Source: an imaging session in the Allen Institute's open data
# One picture, shifting cells: a column of visual cortex in a mouse that quit its task and ran

A picture that stays the same on the screen need not stay the same in visual cortex. In this mouse, the set of neurons answering a given photograph was reshuffled several times a minute. One hidden variable tracked the reshuffling at every depth. It may be the direction of gaze, although that is untested. The depths were affected very differently. Cells 239 µm below the surface changed their responses so thoroughly that their pattern for an image in one state was almost unrecognisable in the other. Cells only 80 µm deeper changed far less.

The mouse made this easy to see. She performed her task for seven minutes, gave up, and ran for the rest of the hour while the same eight pictures kept flashing. Her cortex went on signalling nearly every change of picture that she ignored.

## The circuit and the experiment

Primary visual cortex receives the eye's signals through the thalamus. In the textbook scheme they arrive mainly in layer 4, pass up to layers 2 and 3, and then reach layer 5, which sends output to much of the brain. Each neuron watches a small patch of the visual field, its receptive field. That patch moves whenever the eye moves.

This recording followed 3,297 neurons in a column 400 µm wide, at eight depths from 44 to 318 µm, about 9.5 times a second. The mouse, a five-month-old female, expressed the calcium sensor jGCaMP8s in excitatory and inhibitory neurons alike. The sensor was tethered to ribosomes, which concentrates it in cell bodies and reduces the glow from surrounding fibres. Responses below are changes in fluorescence, or firing inferred from them.

She was in training on a change-detection task, head-fixed on a running disc. A natural image flashed for 250 ms every 750 ms, repeating until another replaced it, and a lick after the switch earned water. Five minutes of grey screen came before and after the hour-long task. Ten showings of a 30-second film ended the session.

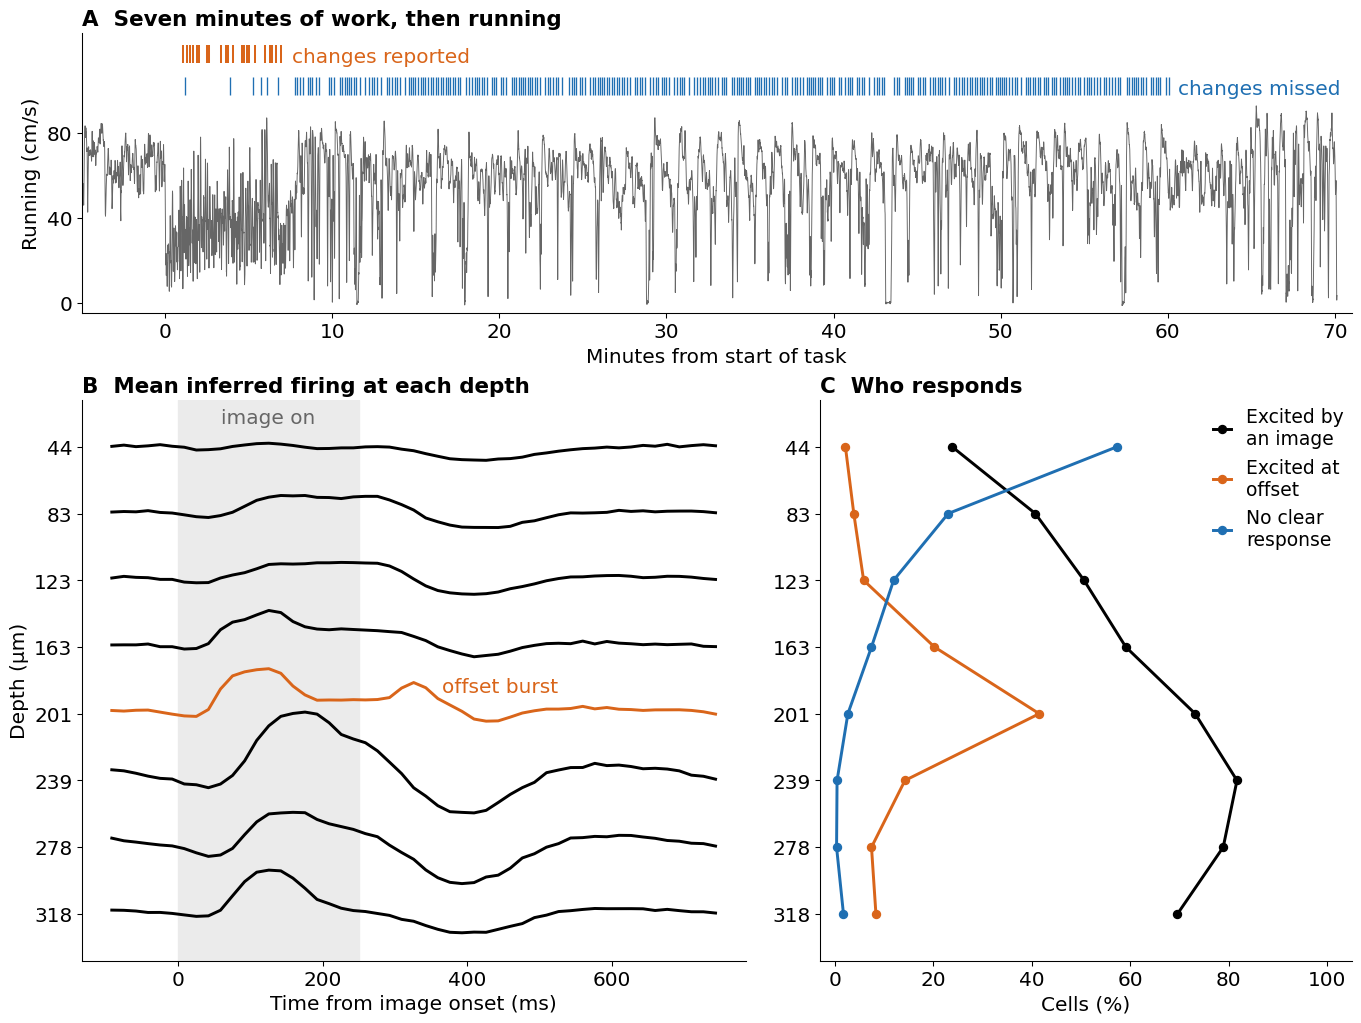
At first she did well (panel A). She reported 22 of 28 changes, with a median delay of 490 ms, and licked to only 10% of comparable repeats. Then she missed all of the remaining 301 changes. She was far from drowsy: she ran 96% of that time, at a median of 61 cm/s, covering about 1.8 km. Why she stopped working is unknown.

## A thin, fast sheet sits in the middle of the column

Neighbouring depths answered the same flash with different timing (panel B). Strongly driven cells at 163 and 201 µm reached half their peak about 75 ms after the image appeared. Cells above them, at 83 and 123 µm, and below them, at 239 and 278 µm, took about 110 ms. Those at 44 and 318 µm fell in between. A faint trace of screen light reached all eight depths at the same moment, so the lead is not an error of the microscope's clock.

The fast sheet also marked the end of the image. At 201 µm, 42% of cells gave a burst when at least one of the pictures vanished. The share was 20% one step above, 14% one step below, and 2–8% elsewhere. Cells at 239 µm instead gave a large, slower response. About 150 ms after the image ended, firing at every depth outside the sheet fell to between a fifth and a third of its usual level between flashes.

Early responses to both onset and offset are what direct thalamic drive should produce. The sheet near 200 µm is therefore probably the input zone, upper layer 4 or the bottom of layer 3. Cell bodies grew from about 10 µm across in the middle depths to 13 µm at 318 µm, which suggests the top of layer 5. Both depths are shallower than usual for these layers, and no tissue staining confirms them. The layer names in what follows are inferences.

## Unresponsive cells gather near the surface

At least one image reliably raised fluorescence by 5% or more in 62% of cells, and such a cell typically answered two of the eight. The share rose from 24% at the top of the column to 82% at 239 µm (panel C).

Many of the others had simply not been shown the right thing. Of 1,048 cells neither excited nor suppressed by any image, 68% followed the film reliably. Only 10% of all cells gave no clear response to images, their offsets or the film. They made up 57% of cells at 44 µm (a thinly populated depth that probably borders layer 1), 23% at 83 µm, and under 3% from 201 µm down.

Upper-layer neurons are known to fire sparsely, and that probably explains part of the gradient. But these cells should not be called blind. Three quarters of them were among the weakest signals in the recording, and more than half still showed faint differences between images.

## A hidden state predicts which cells answer a picture

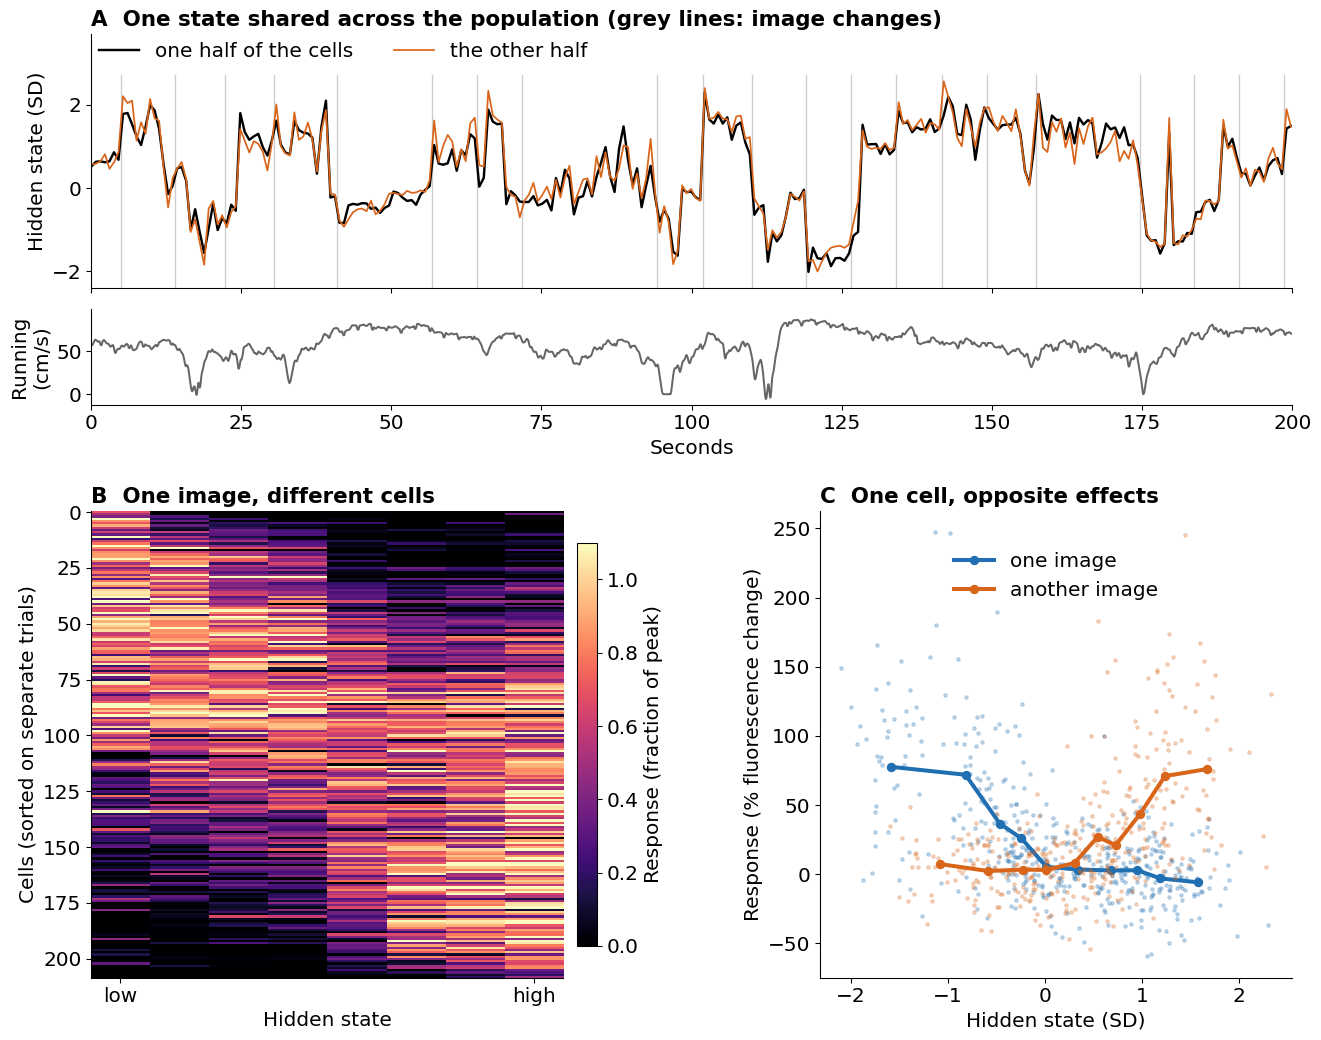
The population's responses to any one image varied along a continuum, called here the hidden state. Two separate halves of the population agreed almost perfectly on where each flash lay along it, with a correlation of 0.97 (panel A). The state outlasted the picture. Its value just before an image change predicted its value just after, although different cells were now firing (correlation 0.75, against at most about 0.2 by chance). It typically persisted for about five seconds. About seven times a minute it jumped by more than one standard deviation between two flashes.

As the state moved, some cells dropped out and others took over (panel B). The comparisons that follow set its lowest fifth against its highest fifth during steady running, when speed was nearly identical, 63 against 62 cm/s. Of strong responses at one extreme, meaning fluorescence rises above 20%, 54% lost more than half their size at the other. Only 6% did so on other trials in the same state.

The population's average pattern for an image correlated at 0.91 with itself within a state and at 0.54 across states. Two different images correlated at 0.20. The state thus altered the pattern about half as much as swapping the picture did. Among well-driven cells, 69% changed their favourite image between states, against 23–31% on a retest within one state.

Arousal is the obvious suspect, but average responses were only about 5–15% larger in the high state. A general change in excitability should also push a cell the same way for every picture. Here, when the state affected a cell's responses to two images, it pushed them in opposite directions 47% of the time, close to a coin toss. Panel C shows a particularly clear case.

Movement of the brain under the microscope fails the same test, since a cell leaving focus would dim for all images. Unresponsive cells also differed in brightness by only 0.5% between states. During steady running the state predicted 8% of the flash-to-flash variance of driven cells on withheld trials. That is modest, because single flashes are noisy, but running speed, elapsed time and overall population activity each predicted less than 1%.

The likeliest cause is eye position. A shift of gaze slides each receptive field onto another part of the photograph. That would help a cell with one image and hurt it with the next, and it would persist when the image changed. Head-fixed mice are known to make rapid, mostly horizontal eye movements averaging about 12 degrees, tied to attempted head turns (Meyer and colleagues, Current Biology, 2020). The state here was also tied to the body: it fell at 82% of spontaneous halts, and over the whole task it correlated with speed at 0.39.

No eye measurements were available, so gaze remains an interpretation. It predicts that activity should slide across the cortical map, and the evidence for that was weak. The two images that evoked the clearest patches of activity shifted them by some tens of micrometres in broadly similar directions. The other six showed no consistent shift.

## The deepest cells keep the picture when the state moves

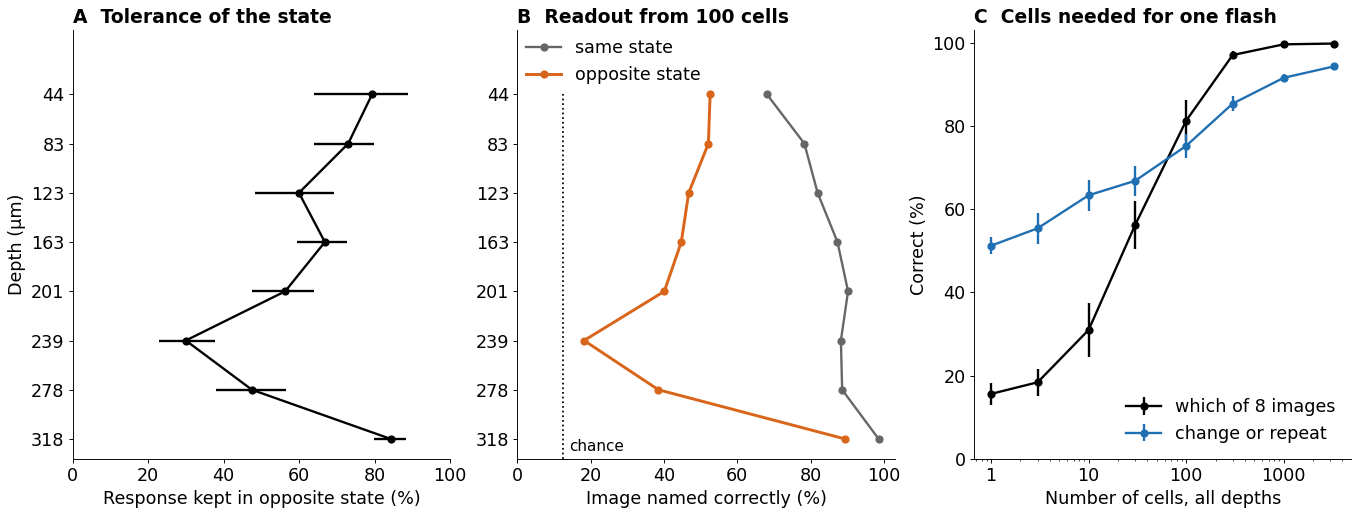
Cells at 239 µm kept only 30% of the size of their strong responses in the opposite state. Cells at 318 µm kept 84% (panel A, with 95% intervals). The upper layers kept 60–79%, but a minority of cells supplied that tolerance. The median strongly driven cell kept 31% at 83 µm and 15% at 239 µm, against 83% at 318 µm.

This matters for any circuit listening to these cells (panel B). A simple weighted sum of 100 cells at 239 µm named the image on 88% of single flashes in the state where it was trained. In the opposite state it scored 18%, close to the 12.5% of guessing. One hundred cells at 318 µm scored 99% and 89%.

The deep cells did not achieve this by answering everything. Driven cells there responded to 2.8 images on average, against 3.2 at 239 µm. The gap in tolerance survived when responses were matched in size, and it appeared in uncorrected fluorescence too. The most strongly driven deep cells did contribute heavily: without the top fifth, the score across states fell to 65%, still above every other depth.

If the state is gaze, the probable mechanism is pooling. A cell with a small receptive field that demands an edge in an exact place loses its stimulus when the eye moves. A cell that sums many such inputs keeps it. Layer 5 neurons are generally reported to have larger receptive fields that care less about exact position. One detail resists a simple ladder from input to output: the fast cells at 201 µm kept 56%, more than the slower cells just beneath them. The middle of this column may hold two kinds of input cell, one specialised for timing and one for spatial detail. That is a guess.

Numbers can substitute for tolerance (panel C). With training across all states, 30 cells drawn at random from the column identified the image on 56% of flashes, 100 cells on 81%, and 300 cells on 97%. Whether the image had just changed was harder to read. Against a chance level of 50%, 100 cells gave 75%, 300 gave 85%, and the whole population gave 94%.

## The change signal outlives the mouse's interest

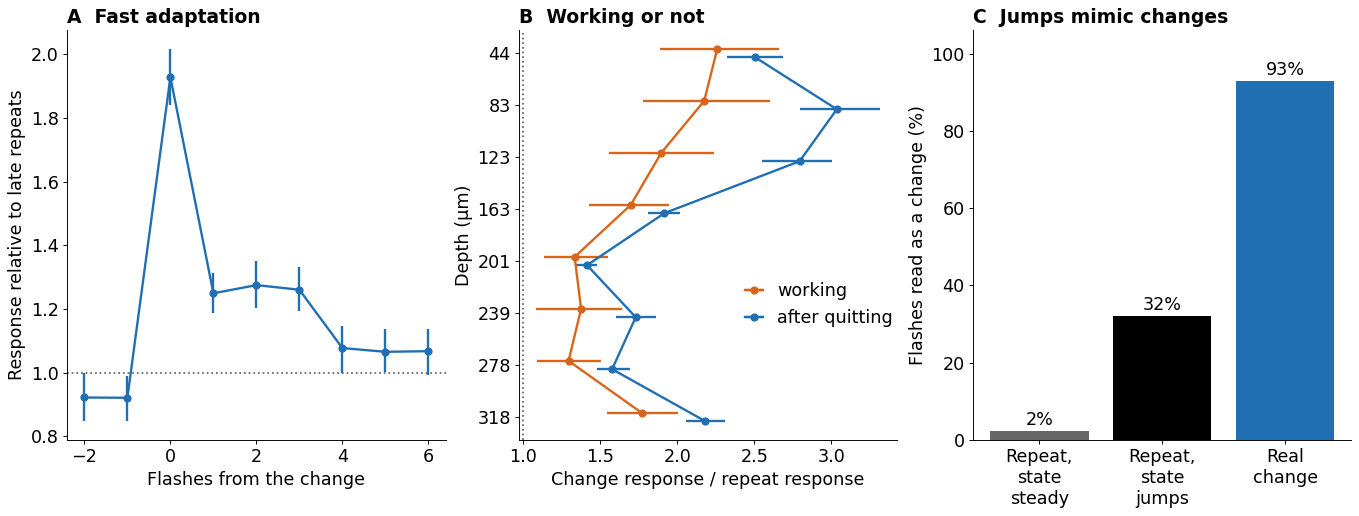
After the mouse quit, a new image still evoked 1.9 times the response of a well-repeated one. One repeat brought the ratio down to 1.25, and four brought it to 1.1 (panel A). The population flagged 288 of the 301 changes she ignored, while wrongly flagging 7% of comparison repeats. Her failure was therefore not a lack of information in this part of cortex.

While she worked, responses were larger overall: 6.6% for changes and 4.1% for repeats, against 4.6% and 2.4% later. The extra response to a change was nearly the same in both periods, and the ratio was, if anything, lower during work, at 1.6. The larger early responses cannot be credited to attention. The working period was also the start of the session, she ran more slowly, and the hidden state sat near its low extreme for 83% of flashes. The state stayed mostly low for seven minutes after she quit, so it did not simply mark engagement.

The preference for change was weakest at 201 µm (panel B). After she quit, the ratio was 1.4 there, 3.0 at 83 µm and 2.2 at 318 µm. The working period showed a similar, flatter profile. The upper cells owed their high ratio to weak responses to repeats. Cortex may add to the adaptation it inherits from the thalamus, which was not recorded.

The previous picture mattered in a specific way. A cell's response to a new image was 11% smaller when the preceding image had also driven that cell. Half to two thirds of the boost survived when the two images drove it equally, and only about 30% when the preceding one drove it harder. Fatigue of the cell could thus explain part of the adaptation, but not all. A weaker, slower memory was also apparent. Images unseen for more than 150 seconds evoked about a third more firing than images seen within the last 20, though with wide scatter.

The adaptation that cell fatigue leaves unexplained fits synapses that weaken with use, so that a new picture arrives through rested inputs. Earlier work on this task found that a network with such depressing synapses could account for both cortical adaptation and the behaviour of mice, without ruling out fatigue of the cells themselves (Hu and colleagues, PLoS Computational Biology, 2021). This session adds that the signal persisted through more than 50 minutes without a reward.

## A jump in the state can look like a new picture

A memory held in tired synapses has a weakness. If the eye moves, an old picture should fall on rested inputs and appear new. When the state jumped between two flashes of the same image during steady running, responses were indeed 40–50% larger than on quiet repeats.

A readout trained on real changes mistook 32% of these flashes for a change, against 2% of repeats with a steady state (panel C). It caught 93% of real changes. The jumps were identified in one half of the cells and the false signals in the other, so the effect is not one set of cells counted twice. But cells that the picture did not drive also fired more, and firing was already up by about a fifth before the flash. A burst of movement or arousal may therefore contribute alongside rested inputs.

These false signals did not explain the mouse's own errors. Only 1 of 30 mistaken licks in the working period followed a change-like response, and all six changes she missed in that period were signalled. The samples are small, but they point to a source other than this signal.

## Halting splits the middle of the column

After quitting, the mouse came to 73 brief halts without licking. These excited 6% of cells and suppressed 14%, whereas randomly chosen moments affected fewer than 0.1%. Firing dipped at every depth as she slowed, and the depths parted company once she stopped. Mean firing rebounded to 37% above its running level at 201 µm, and nearly as far at 163 and 318 µm, but stayed 24% below it at 239 µm. Halts excited 15% of cells at 201 µm and only 3% at 239 µm, where they suppressed 29%. Speed was widely represented: 100 random cells accounted for 49% of its variance, and the whole population for 85%.

The effects were similar whether or not the hidden state jumped. Most halt-excited cells also rose during the five halts on a grey screen, so they seem not to need a picture. When the mouse braked to lick, the suppressed cells fell as usual, but the excited cells barely responded in the same interval. They may register the kind of pause, although those stops came earlier in the session and in quicker succession.

Running is known to raise visual responses in mouse cortex, through neuromodulators and the release of inhibition. Withdrawal of that drive would explain the suppressed cells. The excited cells might be freed from inhibition when their neighbours fall quiet, but that is a guess, and small brain movements at halts cannot be fully excluded.

## What this column suggests

This is one column in one mouse, with each depth sampled by a single plane and cell types unidentified. Within those limits, it shows depths only 40 to 80 µm apart responding in different ways. Cells near 200 µm report promptly that something has appeared or gone. Cells just below give a strong but fragile account of the picture. Cells above emphasise what is new, and the deepest cells together report which picture is present almost regardless of the hidden state.

Part of what would pass for unreliable firing in these neurons was orderly and shared across the column. A record of eye position would show whether the cells were simply reporting, faithfully, a picture that had moved on the retina.

